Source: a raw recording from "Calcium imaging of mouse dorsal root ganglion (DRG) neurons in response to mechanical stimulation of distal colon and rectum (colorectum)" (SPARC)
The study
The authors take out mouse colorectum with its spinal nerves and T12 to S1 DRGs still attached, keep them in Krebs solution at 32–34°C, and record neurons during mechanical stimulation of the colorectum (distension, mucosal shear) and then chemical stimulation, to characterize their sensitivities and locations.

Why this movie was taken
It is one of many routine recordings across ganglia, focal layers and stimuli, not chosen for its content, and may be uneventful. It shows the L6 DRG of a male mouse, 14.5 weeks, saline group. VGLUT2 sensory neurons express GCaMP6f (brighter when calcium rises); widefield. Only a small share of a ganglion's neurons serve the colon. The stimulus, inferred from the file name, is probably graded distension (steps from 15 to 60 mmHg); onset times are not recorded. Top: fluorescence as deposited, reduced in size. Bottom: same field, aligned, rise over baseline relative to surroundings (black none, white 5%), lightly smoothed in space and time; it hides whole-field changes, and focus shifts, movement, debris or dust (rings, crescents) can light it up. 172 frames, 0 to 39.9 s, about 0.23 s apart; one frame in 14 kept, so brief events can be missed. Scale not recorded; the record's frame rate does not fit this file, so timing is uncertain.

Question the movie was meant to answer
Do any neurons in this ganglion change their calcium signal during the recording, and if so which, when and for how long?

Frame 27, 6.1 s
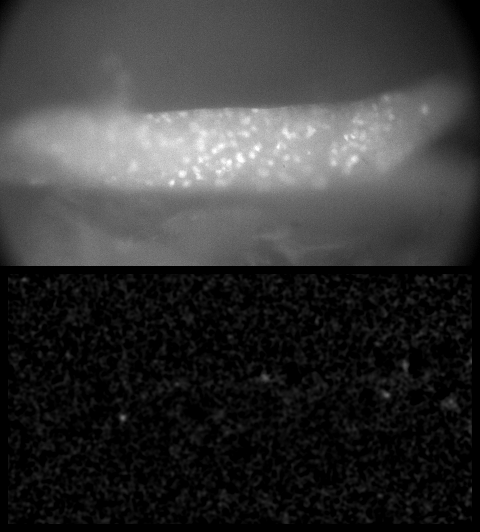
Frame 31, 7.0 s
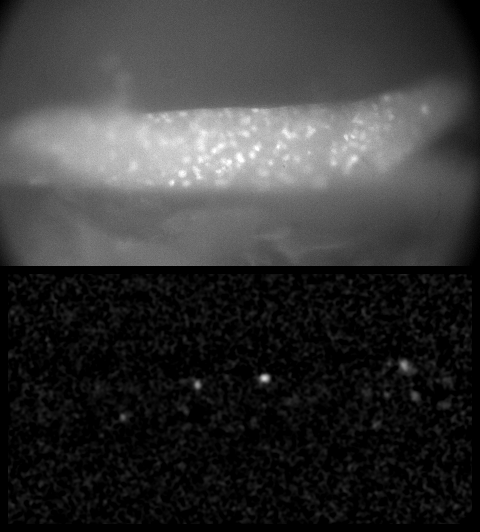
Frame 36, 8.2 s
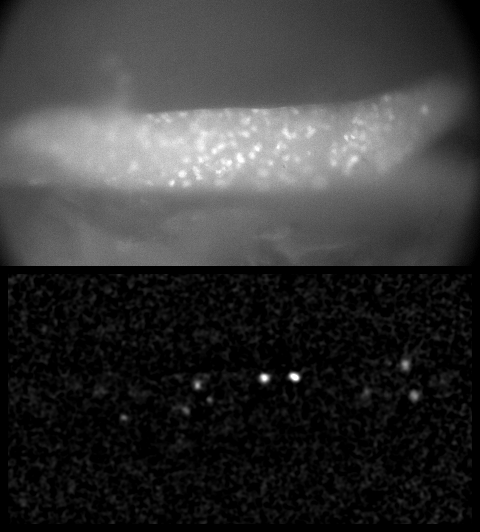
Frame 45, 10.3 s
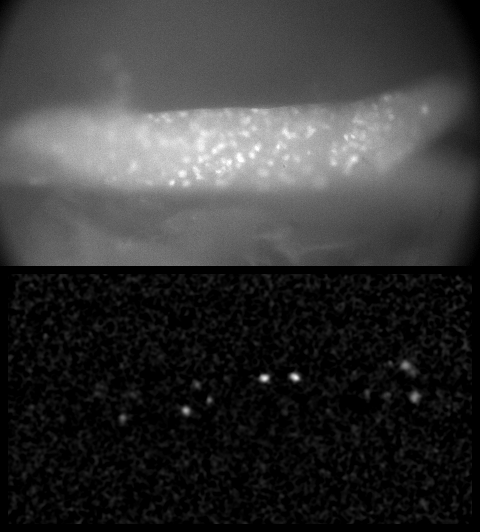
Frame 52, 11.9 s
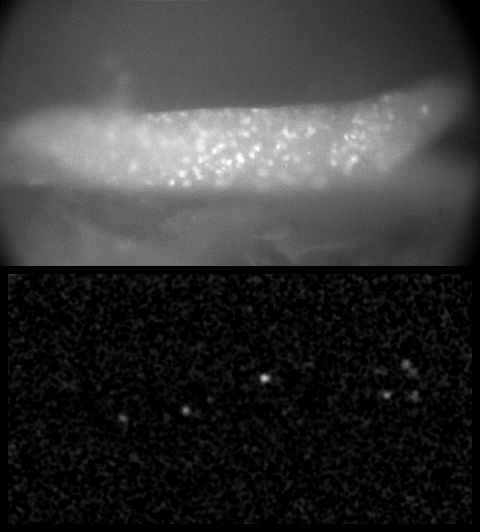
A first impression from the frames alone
A neuron that peaks at or near every lull, more strongly each time, with one more peak after the drive has ended. Seen: this soma is faint at 6.1-6.3 s, clear at 12.4-13.1 s, strong at 19.1-19.4 s and very strong near 25 s. Each time the shared responders are falling or silent. It is strongest again at 30.3-30.6 s, when the others stay down. These maxima lie about 5.5-6.7 s apart. It also has extra peaks (7.5, 10, 21.9, 27.8, 32.2 s), so the rhythm is not clean. Inference: growing maxima at the releases could be an OFF response scaling with the preceding stretch, for example an ending loaded when the wall recoils or the mesentery shifts. An intrinsic burster briefly entrained by the drive could explain the 30.6 s peak. Sustained stretch activating a hyperpolarizing conductance, followed by rebound, is a third possibility. The notes dropped the release idea because the cell is also raised during active phases, but a slow build-up starting late in each phase and peaking in the lull was not tested as one repeating shape. To my knowledge, OFF-type colorectal afferents are not a standard functional class.

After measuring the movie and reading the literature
One irregularly firing neuron, not a clear release response
One nerve cell in this ganglion shows irregular bursts of calcium signal in a single recording, but only 2 of its 9 peaks fall in the pauses between pressure steps, about what chance would give, so a response to pressure release is not shown.

The tests a release response needs most, a recorded pressure trace, varied step lengths and a second distension trial at this focal layer, cannot be run here. Those that could be run mostly went against it. Only 2 of the neuron's 9 peaks fall in the lulls, where chance gives 1.7. Choosing this cell from 16 active spots turns a single-cell p of 0.051 into 0.50; two other spots score as highly. The last of four releases, presumably from the strongest step, is followed by a net fall of 2.8%.

The neuron itself is real. At x 387, y 129 the registered raw signal ranges over 11.9%; 400 random spots never exceed 2.5%. The spot is compact and keeps changing when the tissue hardly moves. Display processing did not create it: its peaks are in the undifferenced top panel under five ROI choices. What misled the still-frame reading was excerpting: stills at 12.4-13.1 and 19.1-19.4 s caught the cell rising, while its maxima came 0.6-0.9 s into the next step. Keeping one frame in 14 could hide single spikes but not bursts lasting a second or more.

The step cells and tissue jumps imply steps near 0.2, 6.6, 13.1 and 19.5 s, released near 5.2, 11.7, 18.2 and 24.6 s, matching the published 5-s steps. Pressures are inferred. Against that clock some evidence favours release: the mean level is higher in 4 of 4 lulls than just before, and 3 of 4 releases bring a net rise. Yet similar rises start outside lulls, and peaks at 28.0 and 30.6 s follow the end of the drive. The growth also ends: 5.7, 7.6, 11.3, 11.1%.

The spot is silent in 5 of 5 other recordings of this field. Only one, shear at the same layer, is a fair test.

I therefore favour irregular bursts in one neuron, starting around the end of the first step and fading about ten seconds after the last. Seen: the bursts and their timing. Untested: their cause, whether soma, colon wall contraction or a weak release drive, and whether the cell serves the colon.

The source papers class afferents by evoked responses; the parts read mention no release class. Irregular spontaneous activity in ganglion neurons is already known from imaging, in about 10% of control neurons. What remains is one further example.

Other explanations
1. Release (OFF) response of a colorectal afferent. About 10%. For: mean level up in 4 of 4 lulls, net rises at 3 of 4 releases. Against: net fall at the last release; 2 of 9 peaks in lulls; family-wise p 0.50; unstimulated peaks at 28.0 and 30.6 s; not repeated.

2. Firing driven by colon wall contractions or sloshing after stretch. About 17%. For: starts with stimulation, outlasts it and dies away; contraction-related firing is known for bladder afferents. Against: no pressure or wall record, and none of 11 other cells shares the timing (correlations -0.27 to 0.11). Untested.

3. Rebound from a stretch-activated hyperpolarizing conductance. About 3%. For: troughs during steps. Against: peaks during steps (10.0, 21.9 s) and after the drive. Calcium cannot show hyperpolarization.

4. Movement, focus or neuropil artefact. About 2%. For: tissue jumps at step edges. Against: compact spot, range far above 400 null spots, peaks kept under 5 of 5 ROI and surround choices, continued activity at 27-33 s with little movement.

5. Ordinary distension afferent with slow adaptation. About 3%. Against: onset responses of 0.1, -0.6 and 1.8%, against 2.9-5.3% in edge cell (264,111).

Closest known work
NEAREST: PMC11017743 (opened): calcium imaging of spontaneous activity in mouse L4 ganglion neurons; about 10% of neurons active in control mice. Same kind of activity; differs in being in vivo, in a somatic ganglion, without colon stimulation. Left as new: one cell in an ex vivo L6 ganglion whose bursts bracket a distension series. This is an instance, not a new kind.

PMC7991386 (opened): same preparation and step protocol; evoked classes only in the parts read.

PMC6513768 (opened): 791 neurons, almost all L6, in the same four classes; a transient is usually above 3% per action potential and recovers in 1-2 s, so peaks here could be a few spikes each. No OFF class in the parts read.

PMC3791392 (opened): maintained stretch evokes ongoing calcium discharge in colonic spinal afferent endings; no release test in the passages read.

PMC13254814 (opened): bladder afferents in L6/S1 roots, classed by filling; no off class in the passages read.

PMC5739434 (opened): rat bladder afferents and transient contractions; a possible mechanism, different organ.

PMC12140901 (abstract only): clustered ganglion firing driven by vessel motion after nerve injury.

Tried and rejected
Movement and focus artefact: rejected. ROI or surround choice: the same 9 peaks appear in 5 of 5 settings (one at 9.8 instead of 10.0 s), with an extra at 32.2 s in two. Clean 5.5-6.7 s rhythm: not supported; intervals 1.2-6.3 s, autocorrelation 0.16 at 6.5 s. Growth with each release: fails for the last. Lock to displacement jumps: mixed signs, -2.3, -0.6, +3.0, +2.2%. Other release-excited cells here: (389,98) rises strongly at one release only (+10.7%) and (202,131) is weakly non-negative at all four (0.6, 0.0, 0.3, 1.4%). In lyr2_1 and lyr3_1 no spot rises clearly at several releases; single rises occur (3.2% in lyr2_1). In lyr3_1 population timing was poor, and in both the release times were extrapolated from the last displacement jump. The first extraction run failed on a software argument and was repeated. Not possible: pressure-aligned test, varied steps, second layer-1 distension trial.

